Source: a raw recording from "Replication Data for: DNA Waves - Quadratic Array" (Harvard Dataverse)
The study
Cell-free polymer physics. Solutions of purified, stained DNA are driven by pressure through a square array of fixed micropillars and filmed. DNA length, concentration, buffer and pressure vary between recordings. Nothing is alive or enzymatically active.

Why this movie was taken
It is one of a pressure series (26 to 2000 mbar among the listed recordings) with the same sample: phage lambda DNA (48.5 kbp), 100 ng/µL, 5x TE buffer with beta-mercaptoethanol (inferred 3%). Here the nominal pressure is 116 mbar; when it was switched on or off is unknown. Widefield fluorescence, 10x, one panel, mid-array (inferred). Grey is DNA-bound dye (YOYO-1 per the paper); brightness roughly follows local DNA amount and illumination. The dark lattice is pillars (pitch about 18 µm); walls are also dark. Single molecules are not resolved. About 1.60 µm/pixel (inferred). 225 frames, 42.1 ms apart, cover 25.26 to 34.69 s of a 60 s recording; each averages two raw frames (exposure 19 ms). Flow direction is not recorded, and fluid can pass several pillars between frames. Contrast is fixed within this movie and not comparable with others. It was not chosen for what it shows and may be uneventful.

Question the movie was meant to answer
At this pressure, how is DNA fluorescence distributed among the pillars, and does the distribution change over time?

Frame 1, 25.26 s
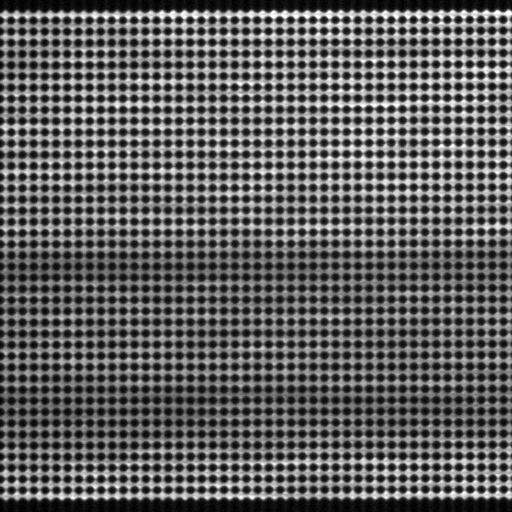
The system is a lambda DNA solution close to the concentration where coils begin to overlap, threading a lattice of rigid pillars. At rest each molecule is a coil about a micrometre across, far smaller than the 18 µm pitch, but its contour is 16 µm or more, so a fully stretched molecule could span roughly one pillar spacing. In a closely similar array, 400 ng/µL of the same DNA in the same buffer was about four times the overlap concentration [PMC10893274], so at 100 ng/µL neighbouring coils should just touch, with little entanglement. Flow through the gaps repeatedly shears and stretches them, while entropy pulls them back; when stretching outpaces relaxation, the solution stores elastic stress. At the higher concentration and high flow speed, such stress gathers DNA into travelling waves [PMC10893274]. The experiment asks whether anything of the kind happens here at 116 mbar.

The DNA is already unevenly distributed. Bright, thin streaks run along lanes parallel to the side walls, many continuing past several pillars, and two broad dim bands extend along the channel, near mid-width and about three-quarters of the way across. DNA-rich and DNA-poor streams probably lie side by side along the flow axis. Uneven illumination could contribute to the broad differences, but hardly to lane-scale streaks. I see no sharp front crossing the lanes. One frame cannot show whether the solution is moving, which way, or whether these bands persist.

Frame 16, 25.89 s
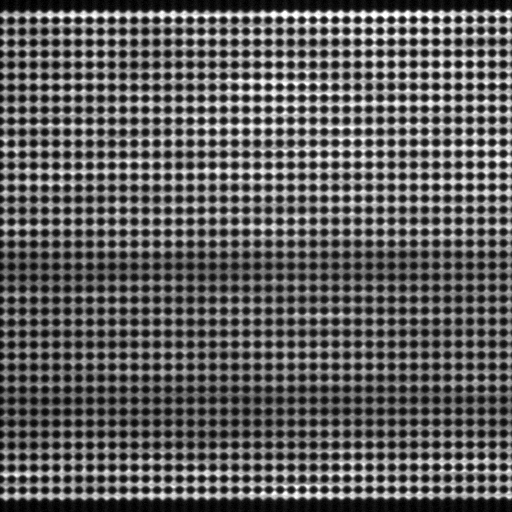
The DNA solution is flowing, and DNA-rich streams are being carried along the lanes. A bright patch beside the wall nearest the outer dim band advances roughly a dozen pillars over about 0.4 s, rightward in this view. Streaks in the other half appear to shift the same way. If these are the same patches from frame to frame, they move at roughly half a millimetre per second, or about 40 ms per pillar pitch. Isolated lambda DNA in water relaxes in about 0.1 s, and overlapping coils should take longer, so molecules here probably meet the next pillar still stretched.

In the other half, several neighbouring lanes brighten together, with dimmer solution trailing behind. This could be loose collective concentration, or just uneven solution arriving from upstream. Its ragged edge is not a distinct wave front. The two broad dim bands barely change while the streaks pass, so they are either long-lived DNA-poor streams or partly illumination.

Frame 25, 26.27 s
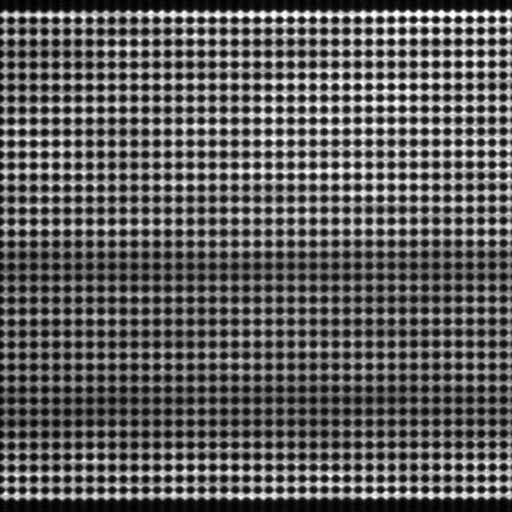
DNA-rich solution keeps streaming through the array, and the multi-lane concentration is now clearly carried with it. In the half away from the mid-width dim band, one bright patch spanning several lanes moves rightward about ten pillars in 0.38 s. Because it can be followed step by step and is not periodic like the lattice, this supports the earlier estimate of about half a millimetre per second. The patch near the opposite wall drifts the same way.

The patch becomes more broken into separate streaks as it travels, probably because speeds differ across gaps and between lanes. It nevertheless survives longer than a single isolated coil's roughly 0.1 s relaxation time. DNA this long diffuses less than a micrometre in that time, so persistence alone does not require elastic stress; that stress may still have gathered the DNA upstream.

Both dim bands stay put, and I see no sharp front. Unevenness is being transported here, rather than visibly building up.

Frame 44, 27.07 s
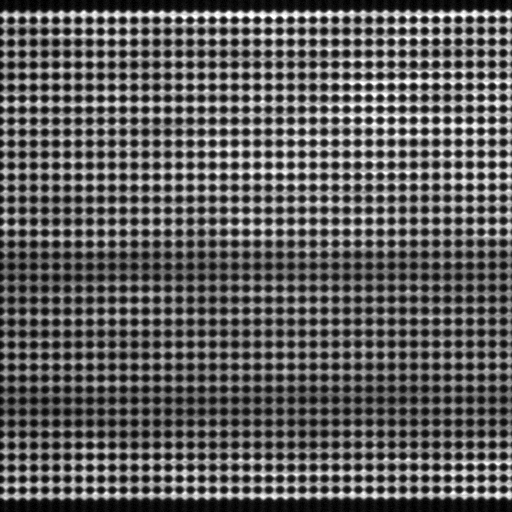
The flow is delivering DNA-rich solution in successive patches, now on both sides of the channel. The multi-lane patch followed earlier leaves downstream, and by 26.8 s another has appeared behind it in the same half. The new patch advances about three pillars per 0.13 s, again close to half a millimetre per second, and by 27.07 s it lies roughly where the first was 0.8 s before. That would put about 20 pillars between them, but a single repeat does not establish a rhythm. Lanes near the wall carry their DNA at about 0.54 mm/s and those nearer mid-width at about 0.50, slowing to 0.43 in the mid-width band, which would help produce the patch's ragged slanted rear.

Equally strong patches, 14 to 17% above their lanes' average, enter upstream in the dimmer half by 26.8 s: one between the two dim bands, another beyond the outer band. Concentrated DNA is therefore not confined to the brighter half. Elastic stress might gather DNA this way upstream, yet uneven supply remains possible.

The dim bands hold their places although the solution in view has been replaced about once since 25.26 s. They are therefore not passing parcels. The mid-width band's edge falls by about a third over three or four lanes, and the outer band's inner edge by nearly a fifth between two neighbouring lanes. A step that sharp favours a continually fed DNA-poor stream over illumination alone.

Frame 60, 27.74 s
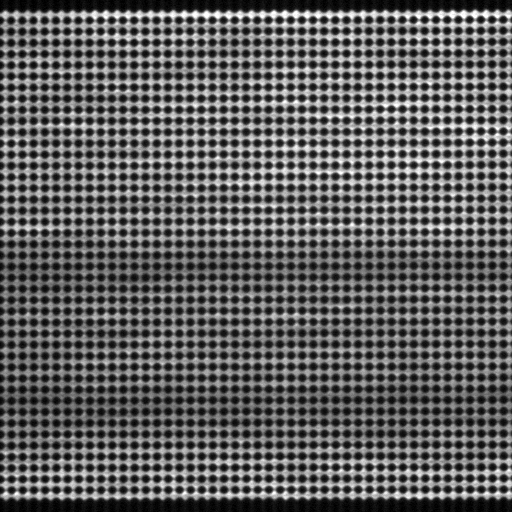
The flow clears the second DNA-rich patch from view, and what follows in that half is more loosely organised. The patch travels about eight pillars by 27.32 s, near 0.55 mm/s and consistent with earlier estimates, and has mostly left by 27.53 s. By 27.74 s, a repeat after 0.8 s should have put a compact patch only a few pillars upstream of the second one's position at 27.07 s. Instead, separate streaks are scattered over many lanes, so a regular rhythm now looks less likely and irregular delivery more so.

The patch between the dim bands stays recognisable, advancing about 19 pillars by 27.74 s, near 0.5 mm/s. A strand nearer the outer band covers only about 15 in the same time, near 0.4 mm/s, so neighbouring streams do not share one pace.

Individual streaks extend about four to six pillars, or 70 to 110 µm. Motion during averaging adds only about one pitch, so each streak probably contains many molecules rather than one stretched chain. Flow along the lanes could draw uneven solution into such strands; elastic stress may help, but these frames do not show it.

The dim bands and the mid-width edge stay in the same lanes, so the lateral pattern outlasts the passing patches.

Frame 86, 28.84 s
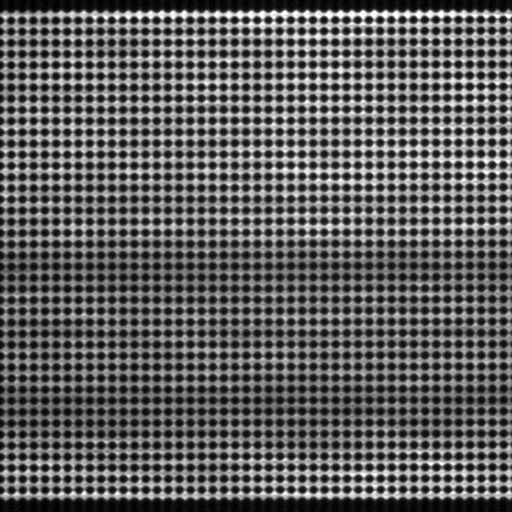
The flow keeps carrying loose, DNA-rich streaks downstream without organising them into a regular wave. In the half that carried the earlier patches, one streak can be followed from 28.12 to 28.46 s, staying close to its lane while advancing about eight pillars, or roughly 0.4 mm/s. A looser multi-lane cluster beside the mid-width edge follows by 28.67 s and advances about five pillars by 28.84 s.

The strongest gathering is now on the other side. In the lanes between the outer dim band and its wall, a cluster about five lanes wide moves downstream at roughly 0.5 mm/s, averaging 5 to 7% above those lanes' usual level over a quarter of the view. DNA-poorer solution, down by about 4%, follows directly behind it. This rich-then-poor succession resembles the earlier patches, so such alternation is not peculiar to one half.

At this speed and pillar scale the Reynolds number is probably below 0.01, so inertia should not produce these fluctuations. Uneven supply or elastic stress remains the likelier source, and I see no sharp front that would favour the latter.

Both dim bands hold their lanes, although the solution in view has been replaced about twice since 25.26 s. Diffusion across one lane would take DNA minutes, against about two seconds to cross the view, so a DNA-poor stream established upstream could keep its edge without being actively maintained here.

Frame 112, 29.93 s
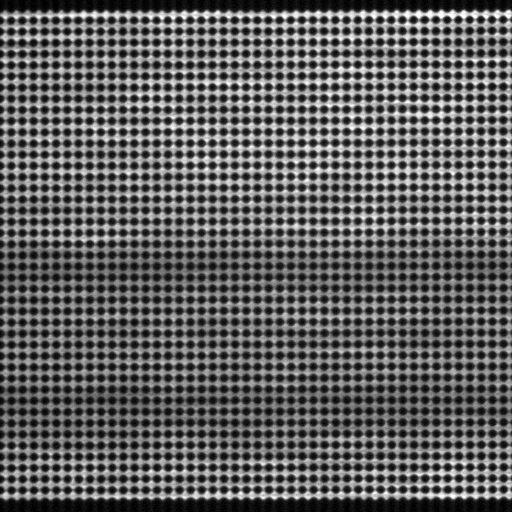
The flow is still transporting irregular DNA-rich parcels, separated now by broad DNA-poorer stretches. The rich cluster beyond the outer dim band leaves downstream early on. In the brighter half, solution 5 to 7% poorer than usual passes through the downstream part of the view across several lanes, and richer solution follows it. Depletion travels with the flow just as enrichment does.

Within the richer solution, a compact cluster spanning about two lanes advances roughly seven pillars from 29.55 to 29.76 s. Two streaks nearer the wall then move about five pillars by 29.93 s. These steps give 0.5 to 0.6 mm/s, the usual pace of these lanes, which stays near 0.55 mm/s; the mid-width band moves at about 0.44. The slower strands seen before therefore need no general acceleration to explain them.

The cluster keeps its lanes and rough shape for 0.2 s, and the streaks show no obvious sideways wandering. In other viscoelastic flows through pillars, strong elastic fluctuations can make paths switch lanes. Their absence in these parcels favours passive transport over this stretch, though weaker fluctuations or elastic gathering upstream remain possible.

By 29.93 s, a DNA-rich strand about nine pillars long lies directly against the mid-width dim band without visibly spreading into it. Little DNA is probably exchanged across that edge, as expected for lane-following flow with slow diffusion. Both dim bands persist.

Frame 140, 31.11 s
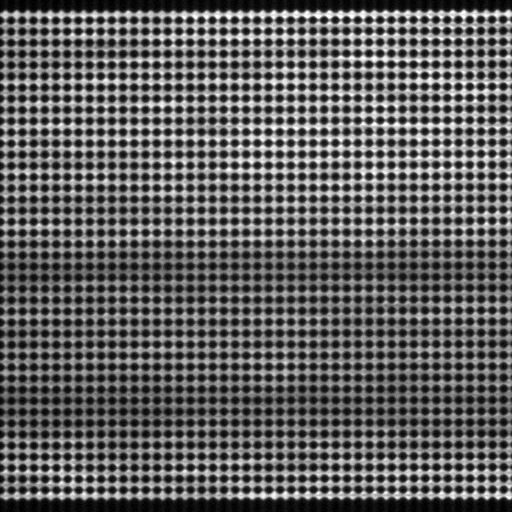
The DNA solution keeps streaming along its lanes in the same regime, carrying scattered DNA-rich strands without organising into a wave. In the brighter half, one short strand stays in its lane from 30.52 to 30.90 s and advances eight or nine pillars, about 0.4 mm/s. A small patch near the opposite wall moves at a similar 0.4 to 0.5 mm/s between 29.93 and 30.31 s. Individual strands vary, but taken over many parcels the streams have distinct speeds: about 0.54 mm/s in the lanes near either wall and only 0.40 to 0.43 in the dim bands. The DNA-poor streams are therefore slow streams too, which illumination could not produce.

With gaps of about 4 µm, as in a closely similar array [PMC10893274], those speeds imply shear rates of 100 per second or more. Relaxation should take longer than an isolated coil's 0.1 s but less than the 1.43 s measured at four times this concentration [PMC10893274]. Stretching should therefore outpace recoil, so the molecules are probably extended, yet no sharp front or lane-switching appears.

Streaks look strongest in the brighter half, but relative to their own lanes they vary by about 5 to 6% in rich and poor streams alike. Stronger elasticity in the DNA-rich lanes is therefore not evident. Both dim bands persist after about three replacements of the solution in view.

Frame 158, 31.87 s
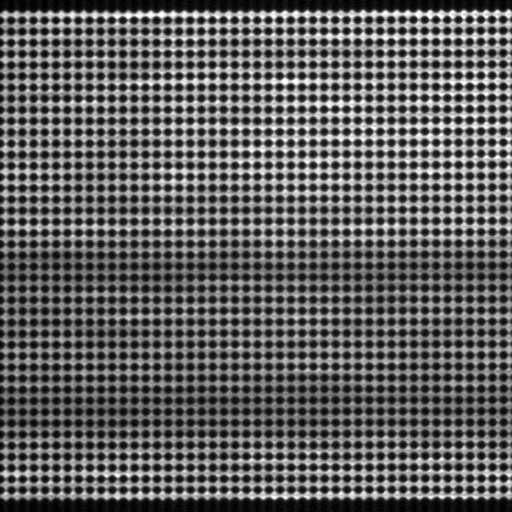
The solution remains in the same transport regime, with DNA-rich strands passing through at unequal strengths in different lanes. By 31.87 s the brighter half carries many short strands scattered over its lanes, with no common front across them.

The dimmer region between the two dim bands behaves a little differently. There a faint, slanted brightening, about 3% above average and roughly ten lanes wide, is carried downstream at about 0.4 mm/s, and around 31.5 s it seems to reach into the outer band. So weak a rise could be chance overlap of separate streaks, or a loose collective gathering; it is not a sharp front. Its slant cannot be read as a wave angle while streams slide past one another.

A narrow strand three or four pillars long (about 60 µm) is clear beside the inner edge of the outer band by 31.74 s and shifts a few pillars downstream by 31.87 s, still confined to one lane. It is much sharper than the faint brightening around it, so it looks more like a separate filament of unevenly mixed solution, although upstream stretching could have drawn it out.

Both dim bands hold their lanes. Less than half of the solution in view is replaced during this interval, so their persistence adds only modestly to the earlier evidence.

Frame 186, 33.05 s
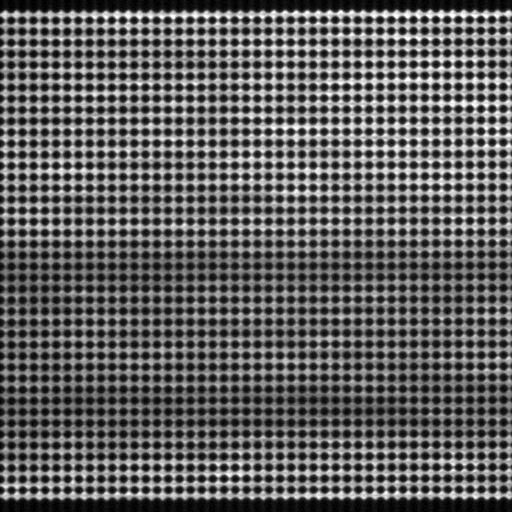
The flow again delivers DNA-rich solution as a loose multi-lane cluster, so the more scattered delivery of the last few seconds was not a lasting change. In the brighter half, several neighbouring lanes concentrate together at 32.46 s, with dimmer solution behind. This cluster advances about nine pillars by 32.84 s, roughly 0.4 to 0.45 mm/s, and then breaks into separate strands. By 33.05 s a fresh cluster is entering upstream in lanes nearer mid-width. Neither brightens along a sharp line.

A compact patch near the opposite wall covers about twelve pillars between 32.67 and 33.05 s, nearer 0.6 mm/s, close to the usual 0.56 there. That solution is among the DNA-richer streams, while the DNA-poor bands keep to 0.40 to 0.45 mm/s. If fewer molecules simply meant lower viscosity, the order should be reversed. Slow streams may instead be retarded upstream, or the fast streams may be shear-thinned more; the movie does not decide.

Both parcels travel at plausible fluid speeds, which fits carried concentration better than a wave moving through the solution, though elastic gathering upstream remains possible. Both dim bands hold their lanes.

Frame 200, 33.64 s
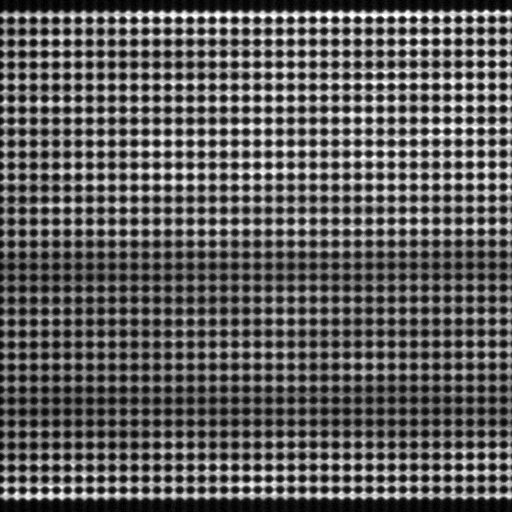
The flow brings in the most concentrated broad cluster seen so far. In the brighter half, about eight neighbouring lanes between the wall and mid-width rise together by roughly 10%, and by 33.64 s solution about 6% poorer than usual follows directly behind them. The cluster moves downstream at about 0.5 mm/s without a sharp leading line. Such joint brightening could mean that the lanes were loaded together upstream, by elastic coupling or by uneven supply; nothing here shows the DNA being gathered within view.

Ahead of it, one strand about four pillars long, left from the last cluster, can be followed for the whole interval. It advances about 15 pillars in 0.59 s, or 0.45 to 0.5 mm/s, at a nearly even pace. It stays in its lane and keeps roughly its length, so the flow within that lane looks steady and any elastic fluctuation is too weak to divert or break up the strand over this stretch. This strengthens the case for passive transport here, without showing how either the strand or the cluster formed upstream.

Between the dim bands, a faint patch covers about two lanes and advances a few pillars from 33.43 to 33.64 s. Both dim bands hold their lanes.

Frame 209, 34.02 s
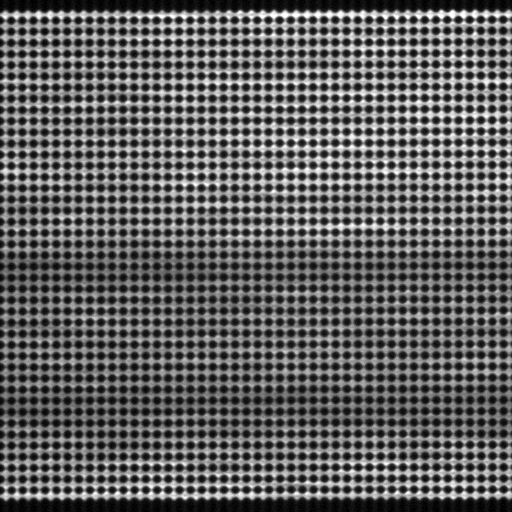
The flow keeps carrying irregular DNA-rich parcels, and not all lanes move at one speed. Beside the wall nearest the outer dim band, bright patches enter and advance at roughly 0.5 to 0.7 mm/s; a patch still coming into view can seem faster. Over all parcels these wall lanes move at nearly 0.6 mm/s, only slightly ahead of the lanes near the opposite wall. In the brighter half, part of the last broad cluster moves about four pillars from 33.89 to 34.02 s, near 0.5 mm/s, fading as it travels. The large contrast is with the DNA-poor bands, at about 0.4 mm/s. Both edges of the channel therefore flow faster than its middle, so a single wider gap beside one wall cannot be the whole explanation.

By 34.02 s, a concentrated strand about seven pillars long also runs along one lane, a lane or two from the mid-width edge. At 120 to 130 µm it is far longer than one stretched molecule, so it must contain many. The DNA-poor side shows no matching increase, and both dim bands hold their lanes. I see no sharp front.

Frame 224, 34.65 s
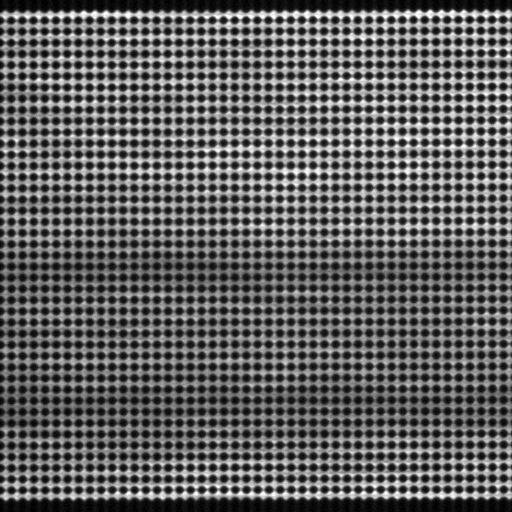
The flow carries a DNA-poorer stretch downstream in the brighter half and fills in behind it with another loose multi-lane cluster. The long strand beside the mid-width edge moves about six pillars from 34.02 to 34.23 s, near 0.5 mm/s, staying in its lane before becoming hard to follow. After 34.23 s, DNA-rich solution enters across the lanes nearest that half's wall, and by 34.65 s it occupies roughly the first 15 pillars at 5 to 7% above those lanes' average. Its front is ragged, and individual strands within it lengthen or fade unevenly. This could be lane-to-lane shear or simple uneven mixing.

Both dim bands again keep their lanes. Since 25.26 s, the solution in view has been replaced about six times in the fast lanes near the walls but fewer than five times in the dim bands, so at this pressure the lateral pattern of DNA and of speed is steady while strands and clusters vary irregularly on top of it. Because the dim bands are also the slow streams, illumination alone cannot account for them. I see no sharp front, regular wave or sustained lane-switching. Transport explains the motion here. Whether uneven supply or elastic stress upstream formed the clusters remains unresolved.

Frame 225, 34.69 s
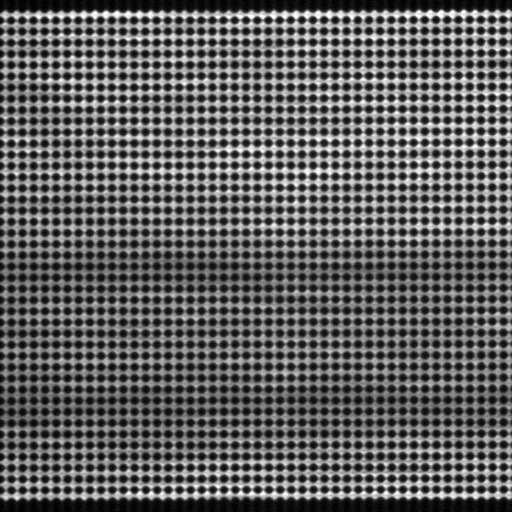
The flow carries the latest DNA-rich cluster one small step downstream, and nothing else visibly changes. In the brighter half, a concentrated strand and a broader patch a couple of lanes closer to mid-width both advance between one and one and a half pillars in 42 ms. That is roughly 0.4 to 0.6 mm/s, in line with the longer tracks. Each stays in its lane and keeps nearly the same form, so over this step the motion looks like transport, with no sign of DNA gathering locally. Both dim bands are unchanged.

Because the solution crosses about one pillar spacing per frame, this sampling cannot resolve how DNA stretches and recoils around a single pillar. Elastic stress within each gap may therefore be substantial and still go unseen. At this pressure the record shows steady lateral bands with irregular strands and clusters carried through them. It leaves open whether those clusters come from uneven mixing or from elastic effects upstream.

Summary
Pressure drives lambda DNA, near its overlap concentration, through pillar gaps where shear should stretch it faster than it relaxes. From 25.26 to 34.69 s, DNA-rich strands and multi-lane clusters travelled along the lanes at about 0.4 to 0.6 mm/s. Compact clusters passed in the brighter half at about 25.5 to 26.3 s and 26.8 to 27.5 s, between the dim bands from 26.8 s, and beyond the outer band at about 28 to 29.2 s. Scattered strands and DNA-poorer stretches followed. Looser clusters returned at 32.5 s, 33.1 to 33.8 s (the broadest strong one) and after 34.3 s, without a regular rhythm. One strand kept its lane, length and pace from 33.05 to 33.64 s, as expected if the flow simply carries it.

Two dim bands, near mid-width and three-quarters across, stayed in the same lanes throughout. They were also the slowest streams, at about 0.41 mm/s against 0.5 to 0.6 near the walls, and each speed stayed steady. The solution in view was replaced about six times in the fast lanes and fewer than five in the bands, so these are probably continually fed DNA-poor streams. Fluid speed was not measured independently, so concentration waves slower than the fluid remain possible.

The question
At 116 mbar, DNA fluorescence is uneven at two scales. A steady lateral pattern has a brighter half, two dim bands, and bright solution beside the far wall (compare 25.26, 31.11 and 34.69 s). Fluctuating strands and ragged clusters, varying by about 5 to 6% of each lane's own level, move through it (27.07, 33.43 and 34.65 s). The local distribution therefore changes over fractions of a second, while the broad pattern shows no clear trend. I saw no sharp front, regular wave or sustained lane-switching.

The movie answers the descriptive question clearly for this window and position, but the cause only partly. Illumination alone does not make the bands: at 26 and 66 mbar, dim streams lie in other lanes. Uneven supply, elastic gathering upstream and slow waves are not separated, and neither onset nor later behaviour is shown.

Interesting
1. The dim bands keep edges from one to about four lanes wide. In a closely similar array, stripes at low flow speed were put down to uneven sample and viscoelastic focusing in the inlet channels [PMC10893274], and sideways exchange is slow. Persistence is certain; the cause here is a guess. Test: image from inlet to outlet, and run a uniform dye.

2. Fluctuations grow with pressure. Over equal lengths of passing solution they are about 1.3% at 26 mbar, 2.2% at 66 and 5% here. A fixed unevenness in the sample should not grow like this, so flow probably amplifies it, perhaps elastically; a changing supply between recordings is not excluded. Moderately sure. Test: repeat pressures in random order, with shorter DNA as a weakly elastic control.

3. DNA-poor streams are slow here, although lanes at 66 mbar all move at about 0.2 mm/s, dim stream included. Speed also rises faster than pressure, from about 0.2 to 0.5 mm/s between 66 and 116 mbar, as shear thinning would allow. Fast streams may thin more, or slow ones may be partly blocked upstream. The speed difference is well supported; the cause is open. Test: map bead velocities in every lane, with and without DNA.

